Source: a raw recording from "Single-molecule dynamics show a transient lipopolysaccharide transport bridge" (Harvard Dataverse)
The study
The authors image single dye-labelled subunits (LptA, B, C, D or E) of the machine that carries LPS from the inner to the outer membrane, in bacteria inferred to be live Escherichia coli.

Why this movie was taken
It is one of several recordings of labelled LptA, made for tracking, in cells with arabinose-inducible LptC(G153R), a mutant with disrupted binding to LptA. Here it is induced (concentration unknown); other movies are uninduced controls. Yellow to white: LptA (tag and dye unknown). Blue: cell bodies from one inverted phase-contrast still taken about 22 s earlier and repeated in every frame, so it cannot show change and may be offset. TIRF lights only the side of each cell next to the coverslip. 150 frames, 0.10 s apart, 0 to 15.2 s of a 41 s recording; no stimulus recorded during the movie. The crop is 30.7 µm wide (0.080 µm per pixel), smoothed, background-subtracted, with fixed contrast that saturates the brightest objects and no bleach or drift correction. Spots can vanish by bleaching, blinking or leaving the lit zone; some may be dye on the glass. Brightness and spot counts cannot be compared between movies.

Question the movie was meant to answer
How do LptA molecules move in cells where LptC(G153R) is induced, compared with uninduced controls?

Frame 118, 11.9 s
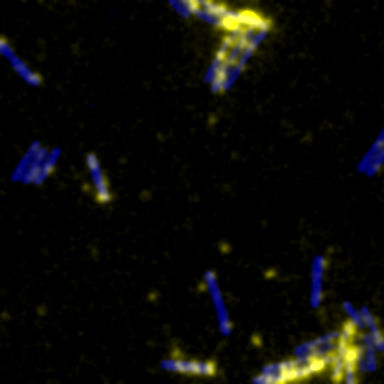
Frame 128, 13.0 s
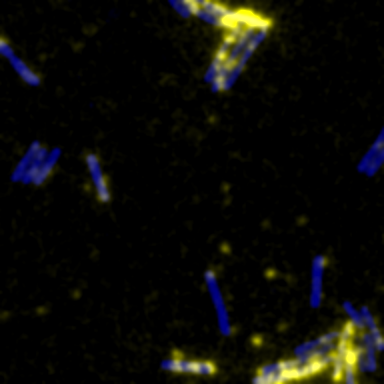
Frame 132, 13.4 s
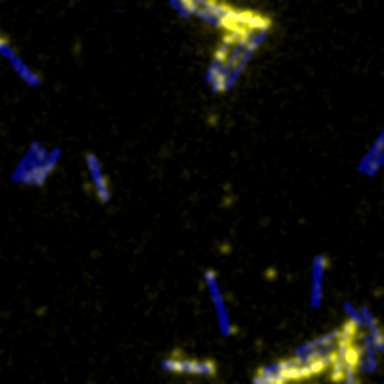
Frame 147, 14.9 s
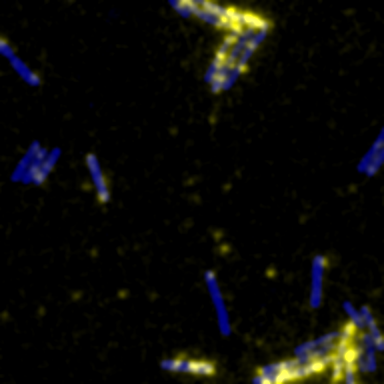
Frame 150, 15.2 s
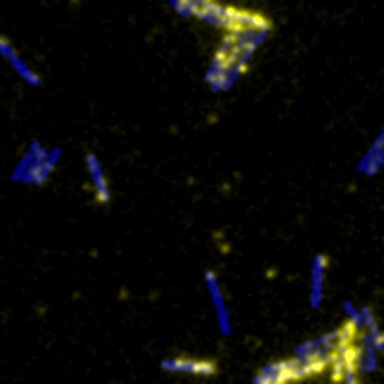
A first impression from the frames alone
LptA in a slow-wandering state, neither fixed nor freely periplasmic. Seen: a compact LptA spot moves about 0.7 µm toward mid-cell and back, through intermediate positions in steps of 0.1 to 0.2 µm per frame. Polar LptA in the same cell and spots on the glass keep their places. The notes estimate roughly 0.1 to 0.2 µm²/s. Established: outer-membrane proteins such as LptD are essentially immobile, and a small free periplasmic protein is expected to be faster. Inference: the molecule may be LptA riding on a mobile inner-membrane partner (LptB2FGC not docked to LptD), LptA oligomers, or LptA rebinding repeatedly. Riding on an unbridged inner-membrane complex is a specific alternative to release into the periplasm, and would fit if native LptC is present or LptC(G153R) keeps residual affinity.

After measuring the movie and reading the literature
One LptA spot drifts slowly along its cell
In one bacterium, one labelled LptA spot appears to glide about 0.7 micrometres along the cell and back in 1.3 seconds, too slowly for a freely floating protein, but tracks counted as moving turn up in control cells too, so nothing ties it to the mutant partner protein.

First, what could not be tested. No movie I could open marks a partner protein, uses fixed cells or runs at 10-20 ms, so the carrier of this LptA is inference. The one runnable test of a mutant effect, comparing uninduced cells, did not support it.

LptA is the soluble periplasmic link of the LPS bridge. Bound through to LptDE in the outer membrane it should hardly move; free in the periplasm it should cross a micrometre within a few frames. The reader saw a spot doing neither.

In one cell, one compact spot appears at frame 133, glides 0.68 µm, returns and vanishes after frame 145. The same cell provides a control: two LptA spots, fixed for the first 50 frames, have D of about 0.001 µm²/s, against 0.19-0.21 along the axis for the moving one. Simulations allow about 0.1-0.6 and reject immobility and 2-3 µm²/s. Two blinking fixed sites are disfavoured even when optimised: the moving spot wins 12 of 13 frames, and simulated blinking never gives such a ratio. Three fixed sites are nearly as good (ratio 1.11, 8 of 13 frames), so the proof of continuous motion is not absolute.

Could processing have made it? Smoothing and 2x enlargement cannot move a spot while fixed spots in the same pixels stay put. The fixed background and phase still do not change. The 100 ms exposure does matter: it averages sub-frame stops, so a slow state and fast rebinding look alike. TIRF shows a projection of one side only. Picking 13 frames by eye favours a striking excursion; the apparent out-and-back is unremarkable for Brownian motion (17% of simulated tracks have as high an MSD exponent).

The link to LptC(G153R) fails. Mobile tracks number 68 of 260 in three induced movies and 21 of 107 in two uninduced (p=0.23); other4 alone against uninduced gives p=0.088. An earlier, stricter tracker favoured induction but missed this episode. In-cell excess over off-cell background is significant only in other4; in the main movie it is 6/53 against 8/119. A common mobile class is therefore not established across movies, and equality between conditions is not shown either.

An inner-membrane LptB2FGC carrier is simplest: a homologous complex docks an LptA-type protein. Oligomers and rebinding remain open. The nearest paper opened tracks TonB and FepA. The source paper could not be opened, but its title and the recording's purpose make LptA mobility its own subject. I judge this a neat single example of expected behaviour.

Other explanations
1. Fast diffusion broken by repeated rebinding: not excluded at 100 ms. 0.2.
2. Slow periplasmic LptA oligomers or LPS-laden LptA: not excluded; no stoichiometry. 0.12.
3. Fixed molecules blinking in turn: two sites disfavoured; three sites not excluded by fit, but would need ordered switching there and back within 1.3 s. 0.08.
4. Dye or labelled debris crossing the cell: not excluded; tag unknown. 0.05.
5. Noise, drift or stage motion: fixed same-cell and polar spots argue strongly against. Under 0.02.
6. A state specific to induced LptC(G153R): not shown. 68 of 260 in-cell tracks in 3 induced movies, 21 of 107 in 2 uninduced (p=0.23); best-matched induced movie (other4) against both uninduced 47/162 vs 21/107, p=0.088. Tracks are not independent, so even these p values are optimistic. A modest increase is not excluded.

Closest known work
Nearest paper opened: PMC5147803, single-molecule tracking of inner-membrane TonB and outer-membrane FepA in live E. coli. Same: lateral motion of trans-envelope partners. Differs: other proteins; motion confined to radii of 0.27 and 0.18 µm, with microscopic D 5.4 and 21 µm²/s from millisecond imaging. Left as new: only that one LptA spot moves slowly over 0.68 µm, if the source paper does not already report that class.
PMC10842706 (source; attempted, not available): same data; details not checked.
PMC12498426 (opened): NMR of LptC in LptB2FGC; calls bridge interactions transient; no LptA tracking.
PMC13742822 (opened, abstract only): structure of LptB2FGC with the LptA homologue LptH docked; no mobility in cells.
PMC12738788 (opened): LptB2FG(C) structures; no tracking in the passages seen.
PMC9972910 and PMC10794137: opened, search terms not matched.

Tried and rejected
First script failed on an import. A first tracker (at least 9 frames, no gaps) gave more mobile tracks in induced cells (D above 0.06: main 0/31, other3 17% of 29, other4 11% of 89; uninduced 3% of 31 and 0/22), but missed the reader's own episode, so it was replaced; this result went towards an induction effect. The second tracker (1-frame gap, wider linking) recovers the episode (13 frames, mean D 0.10, Rg 0.23). Injected static spots: none called mobile. Injected movers at axial D 0.2: 66-72% of recovered tracks called mobile. At 3 µm²/s recovery falls to 17/40, 7/40 and 2/40, so fast molecules are missed, and two-dimensional D saturates near 0.11-0.15, so surviving tracks from faster molecules can look slow. Off-cell counts are inflated by bright cells without an outline and link errors. Uninduced examples show shifting spots with blinking, less smooth than the main episode. I had written that the 285/297 pair lost in 12 of 13 frames; rechecking a check it is 13 of 13.

